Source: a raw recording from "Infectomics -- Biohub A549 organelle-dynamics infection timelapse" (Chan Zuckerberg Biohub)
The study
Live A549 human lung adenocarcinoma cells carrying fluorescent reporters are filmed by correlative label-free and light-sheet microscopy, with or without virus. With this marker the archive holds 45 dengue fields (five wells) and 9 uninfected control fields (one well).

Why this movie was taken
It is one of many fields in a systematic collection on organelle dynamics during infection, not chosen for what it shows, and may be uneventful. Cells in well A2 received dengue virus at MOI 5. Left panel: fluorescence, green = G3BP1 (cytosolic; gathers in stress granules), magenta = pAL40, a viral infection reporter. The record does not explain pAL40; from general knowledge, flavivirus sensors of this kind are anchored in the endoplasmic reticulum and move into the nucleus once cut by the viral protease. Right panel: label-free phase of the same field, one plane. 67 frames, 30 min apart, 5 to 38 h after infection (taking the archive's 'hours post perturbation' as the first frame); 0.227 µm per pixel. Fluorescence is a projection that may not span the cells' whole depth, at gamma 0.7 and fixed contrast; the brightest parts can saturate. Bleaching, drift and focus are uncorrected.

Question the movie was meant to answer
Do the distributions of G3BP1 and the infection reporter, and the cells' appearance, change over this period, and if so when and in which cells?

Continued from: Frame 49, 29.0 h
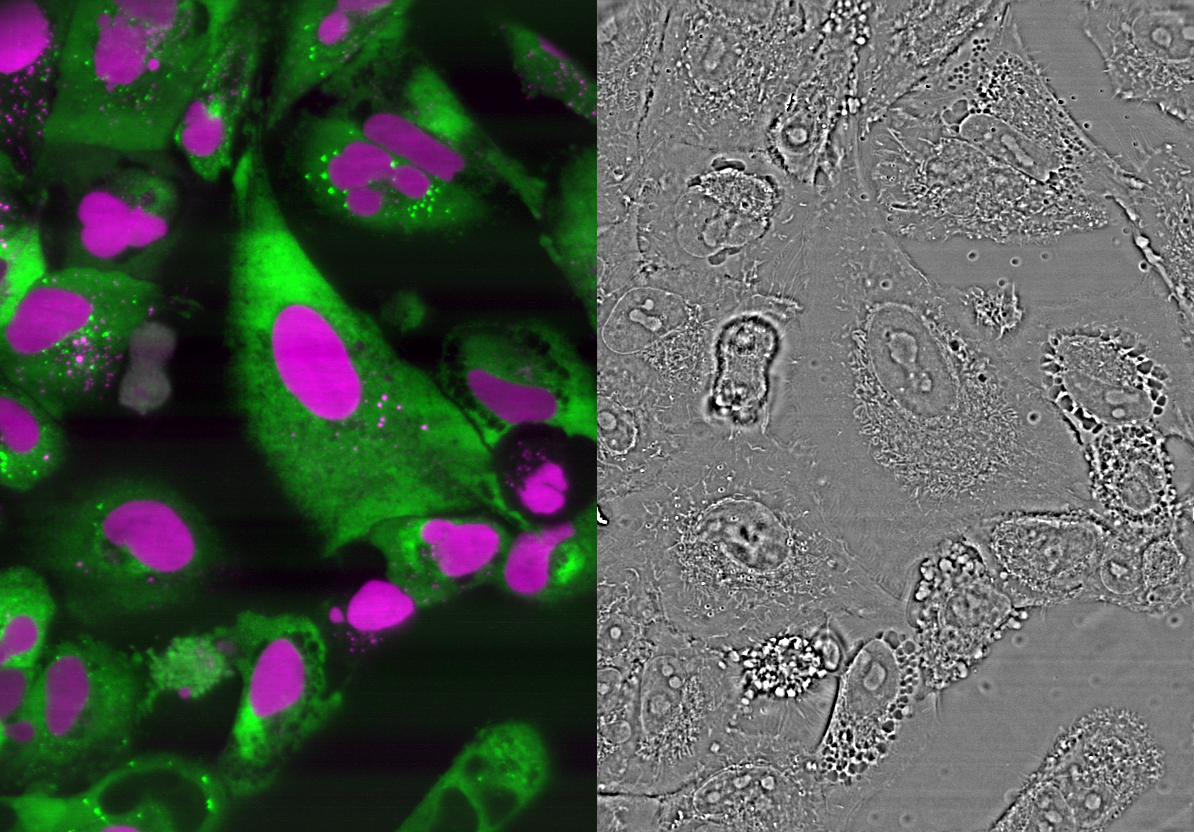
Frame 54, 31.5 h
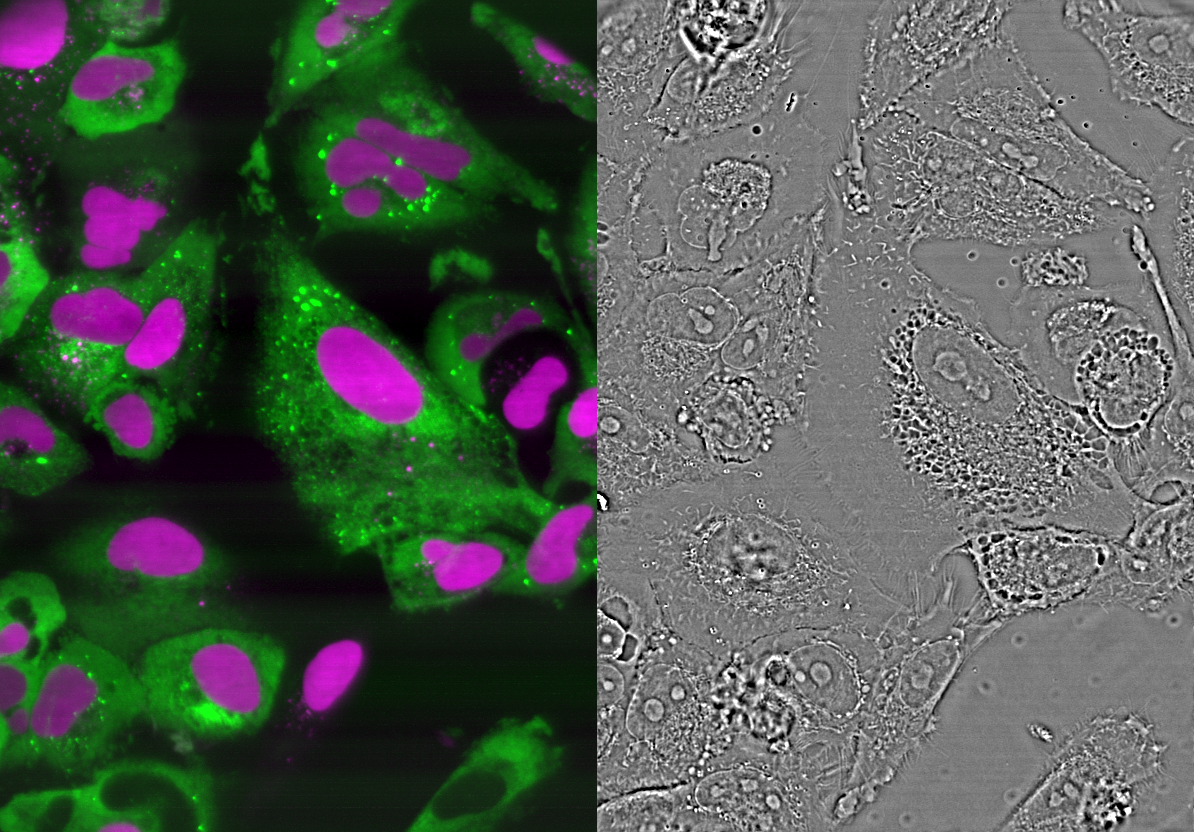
Stress granules now form even in the elongated cell, which had stayed smooth despite strong nuclear pAL40. Vacuoles spread around its nucleus by 31 h, and by 31.5 h G3BP1 foci fill the cytoplasm, including larger ones above the nucleus. Its earlier smoothness was therefore not a lasting block on assembly. Membrane stress may have stalled translation, or viral RNA may have crossed a PKR threshold; order alone cannot decide. The cell to its right gains foci at 31 h and the upper new daughter by 31.5 h, so a shared stress could contribute.

Vacuolation is reversible: the gap-edge cell and the one right of the elongated cell largely lose theirs, while the cell below the elongated one gains them by 30.5 h. The G3BP1-poor cell I called probably injured at 29 h still holds a bright nucleus.

Both daughters reconcentrate pAL40 in their nuclei by 29.5 to 30 h, but the lower contracts and blebs. Two cells collapse: a granule-bearing upper-left cell between 29.5 and 30 h, and the pAL40-poor lower-right cell that carried foci earlier, from 29.5 h, leaving a dense remnant by 31 h. Both resemble apoptosis, so cells that cannot show reporter release also die.

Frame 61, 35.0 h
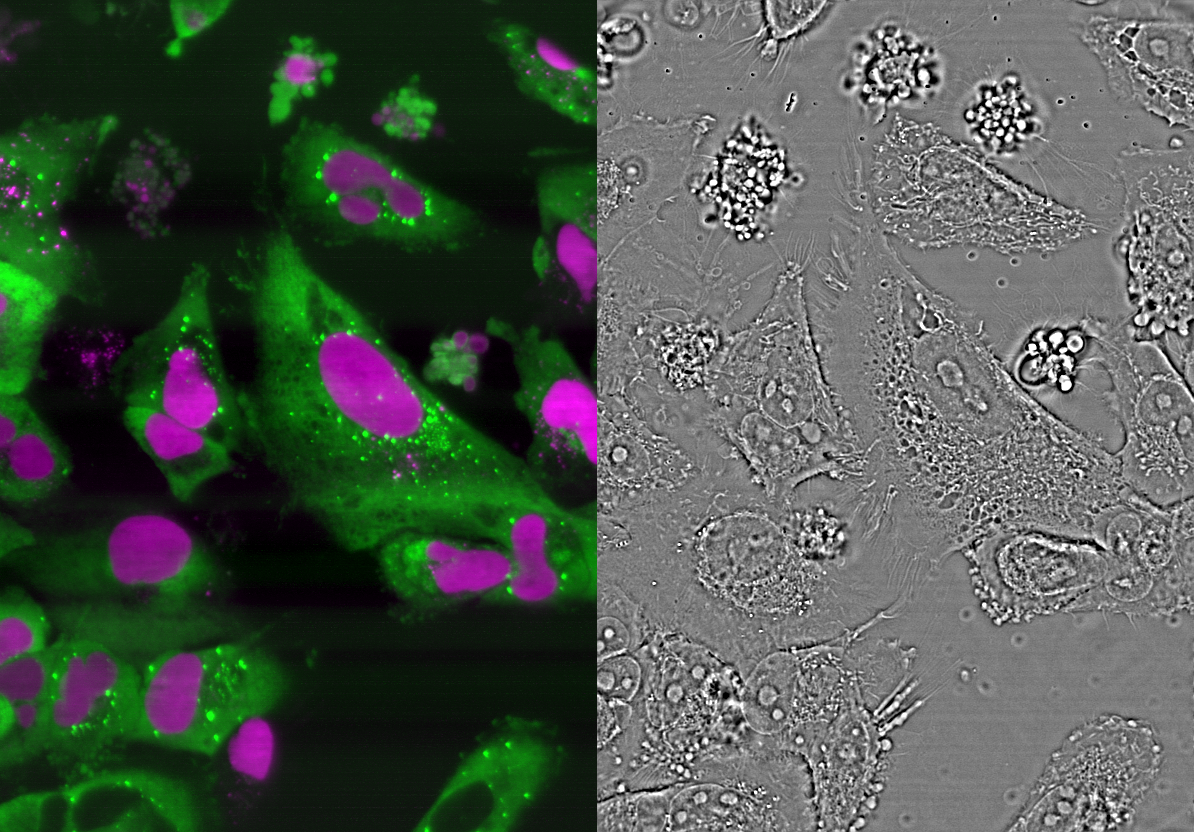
Cell death now comes in a wave. The cell right of the elongated one breaks into blebs at 33 h, although its vacuoles had receded and it had formed granules both early and late. Between 33 and 34 h, the G3BP1-poor cell with the lobed nucleus and the large cell left of the new daughters follow, and two upper cells collapse by 34.5 and 35 h. Most of these resemble apoptosis. The large cell left of the daughters instead leaves a faint ghost, then only pAL40 puncta, suggesting membrane rupture that releases the soluble pool but retains anchored or vesicular reporter. Granule-bearing and G3BP1-poor cells both die, so visible granules are neither protective nor required. Uninfected fields show no such wave over the same hours, so late infection is the likelier cause, with light perhaps contributing.

Nuclear pAL40 also fades in living cells: in the elongated and remains-bearing cells it is now about a third or more below its 22 to 23 h level, as if bleaching outpaces new synthesis.

Survivors still assemble stress granules. The elongated cell's foci gather beside its nucleus as its vacuoles shrink. The gap-edge cell's clump gives way to separate foci by 34 h, and pAL40-poor lower cells gain foci too. The remains-bearing cell vacuolates from 32.5 h and largely recovers, while the contracted lower daughter respreads.

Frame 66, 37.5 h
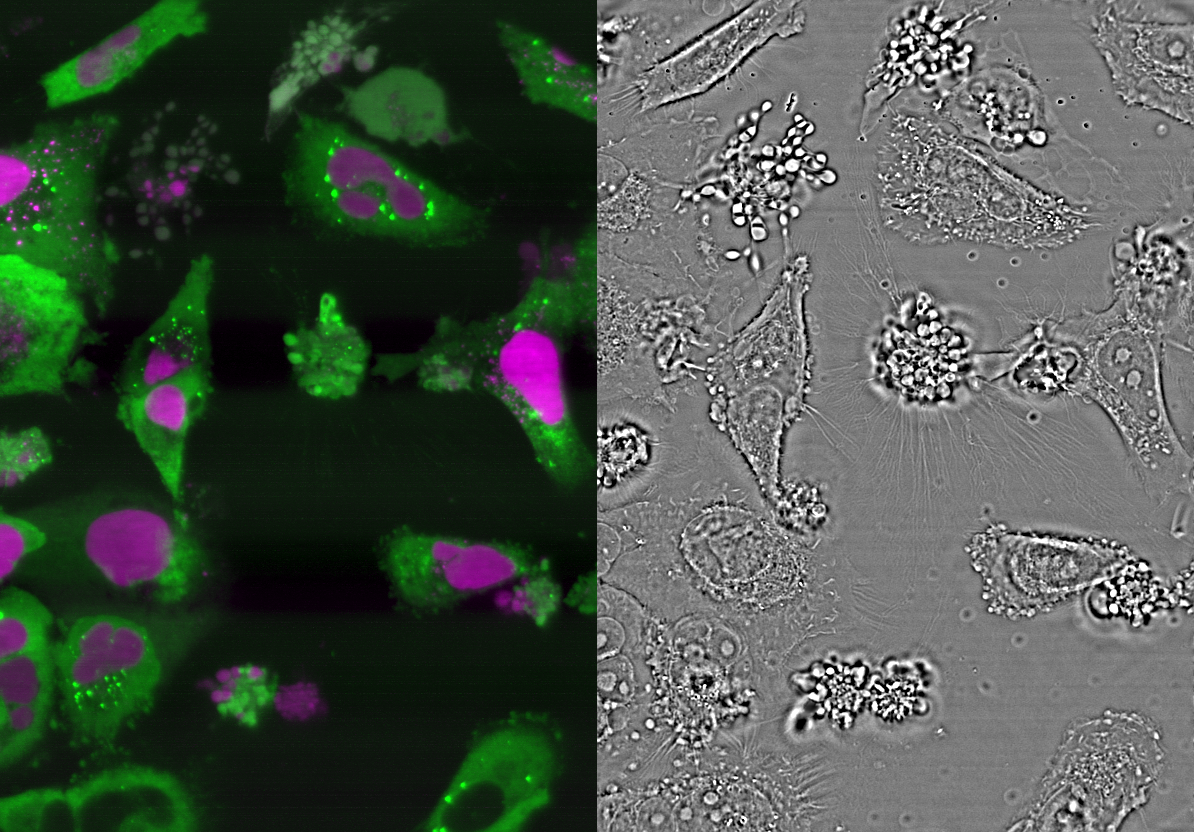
Death now overtakes most of the central cells, including the elongated one, which had stayed free of granules until 31.5 h. Its vacuoles shrink and its G3BP1 foci gather into a dense cluster beside the nucleus by 37 h. Within the next half hour it collapses into a blebbed ball ringed by retraction fibres, and its nuclear pAL40 is lost. Recovering from vacuolation therefore did not save it. Both G3BP1-poor daughters of the 16 h division bleb and lose their nuclear signal at 35.5 h, on opposite sides of the cluster. The granule-rich gap-edge cell and the cell with the dumbbell nucleus, which formed granules at 21 h, follow by 37 h. The abrupt blebbing resembles apoptosis and, being absent from the uninfected fields, is plausibly virus-driven.

One upper corpse swells by 37 h into a smooth, pale balloon, suggesting secondary necrosis.

Granules do not set the time of death: the upper multinucleate cell keeps coarse foci and stays spread, as does the right-hand cell with very bright nuclear pAL40. In the two daughters of the 29 h division, nuclear pAL40 dims as they narrow, first in the granule-bearing upper one from 36.5 h, without vanishing; the lower blebs at 37 h, then restretches. Leakage or early injury is possible.

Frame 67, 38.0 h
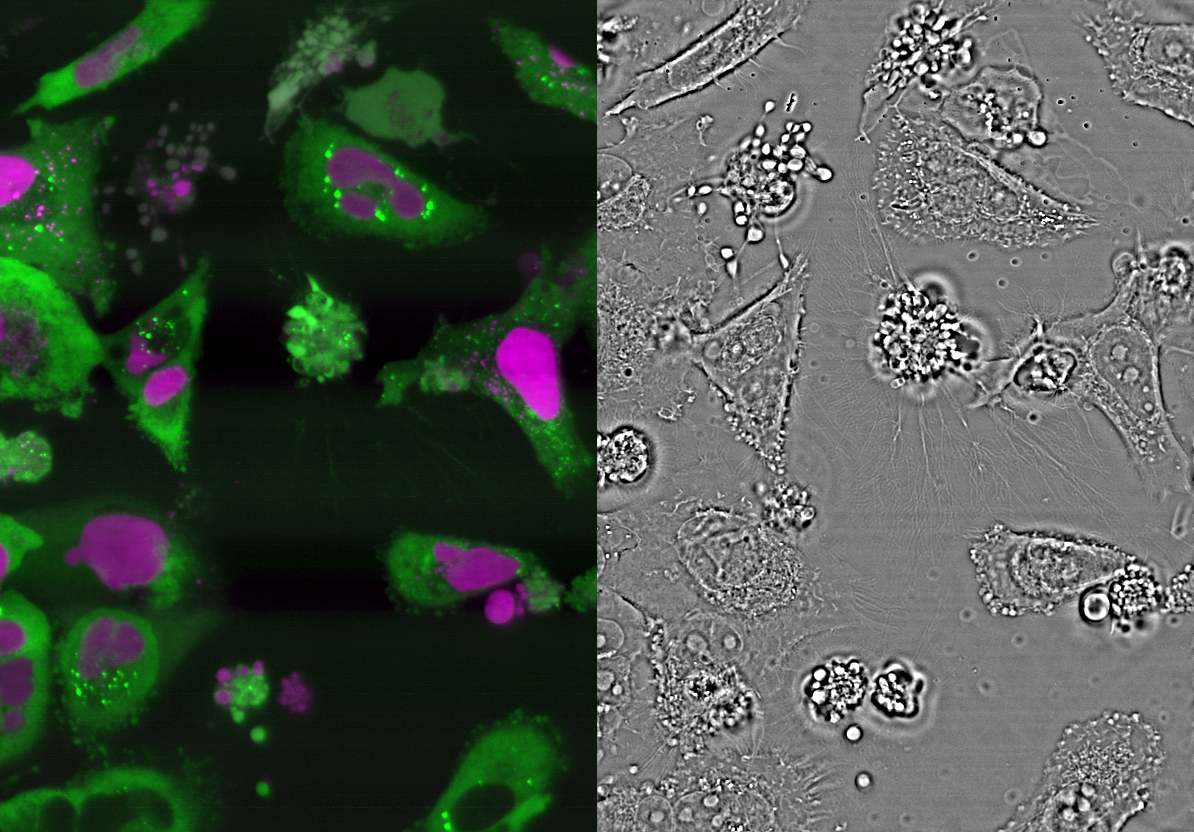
No further cell visibly collapses in this last half hour, while the corpses break down and the survivors keep their two readouts. The two daughters pull in their lower tail and spread sideways toward the cell on their left. Their dimmed nuclei still hold pAL40, so they are injured at most and not clearly dying. The broad remains-bearing cell below them pushes out a pAL40-filled nuclear bud, perhaps a herniation through a weakened lamina; the signal stays confined, so the envelope has probably not ruptured.

The elongated cell's corpse remains a blebbed ball with G3BP1 concentrated in some blebs. The paired lower corpses compact, with small G3BP1-containing bodies now nearby, as expected of late apoptotic fragmentation.

The upper multinucleate cell keeps coarse stress granules, and the right-hand cell its very bright nuclear pAL40. The movie therefore ends with reporter release, granules and death still only loosely coupled from cell to cell. Uninfected fields filmed over the same hours end with dark nuclei, smooth G3BP1 and spread cells, so dengue is the probable common cause, though all of those fields come from one well.

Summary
Dengue replicates on ER membranes, where its protease could free pAL40 to enter nuclei; viral RNA can stall translation through PKR, condensing G3BP1 into stress granules. At 5 h, pAL40 was mostly in cytoplasmic puncta and G3BP1 was smooth. Nuclear pAL40 rose from about 9.5 h in two G3BP1-poor cells, spread to many others by 14 h, largely levelled off by 18.5 to 23 h, then faded in living cells, roughly halving by 37 h in the elongated cell. G3BP1 foci came first in one pAL40-poor cell at 9 to 10.5 h, then in two apparently newly divided cells at 11 to 13.5 h. A later, asynchronous phase began with a clump at 17 h and scattered foci around 20 h, included bright-nucleus cells from 20.5 h, and reached the elongated cell at 31.5 h. Cells kept migrating and dividing, even with bright nuclear reporter. Reversible vacuolation appeared from 26 h. Isolated deaths at about 13.5, 28.5, 29.5 and 30 h preceded a wave from 33 to 37.5 h. Most resembled apoptosis. Some cells survived to 38 h with coarse granules or very bright nuclear pAL40.

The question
Yes: all three readouts change, and dengue is the probable cause. Nuclear pAL40 is faint at 5 h, strong in many cells by 14 h and highest around 18 to 23 h; in two uninfected fields nuclei stay dim to 38 h. The timing matches a published ER-anchored dengue reporter, with onset near 8 h and half-maximum near 14 h [PMC9640912]. The lower-right cells express too little reporter to judge, yet one formed foci and died. G3BP1 changes are later and patchier: brief foci in three cells at 9 to 13.5 h, then granules in scattered cells from about 20 h, still present in the upper multinucleate cell at 38 h. Counts of compact foci rise two- to threefold by 32 to 33.5 h here, but not in the control fields. Cell appearance changes most after 26 h, with vacuoles, then many corpses by 38 h; neither vacuolation nor a death wave appears in those controls. A second infected well behaves like this one. Light may still add to infection stress, and the controls come from one well. Blebbing and lobed nuclei occur in uninfected cells too, so they are not signs of infection.

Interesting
1. Granules and nuclear pAL40 are uncoupled. The elongated cell had a bright nucleus by 14 h but smooth G3BP1 until 31.5 h, whereas the earliest granule formers had dim or reporter-poor nuclei. One of them formed foci again from 25.5 h and died at 33 h, which suggests cycling. Other work found granules suppressed in dengue-infected cells, with only a few sporadically oscillating [PMC5225315], and late PKR-dependent eIF2α phosphorylation in A549 cells [PMC10653888]. Some small foci could instead be RNase L-dependent bodies [PMC7008361]. I am confident in the mismatch, not its cause. Test by staining dsRNA, NS3, phospho-PKR and PABPC1 in the same cells, and by removing PKR or RNase L.

2. Large vacuoles appear and recede within hours, yet several recovered cells later die. They could be swollen endosomes, macropinosomes or ER. Their reversibility is clear and they were absent from two control fields; their identity and link to death are open. Test with ER and endosome markers and dextran uptake.

3. Nuclear pAL40 declines after about 23 h in cells that stay alive, and also in the second infected well. Translational shutoff, so that bleaching and decay outrun synthesis, could explain this; I hold that loosely. Test by measuring protein synthesis alongside reporter loss at lower light dose.

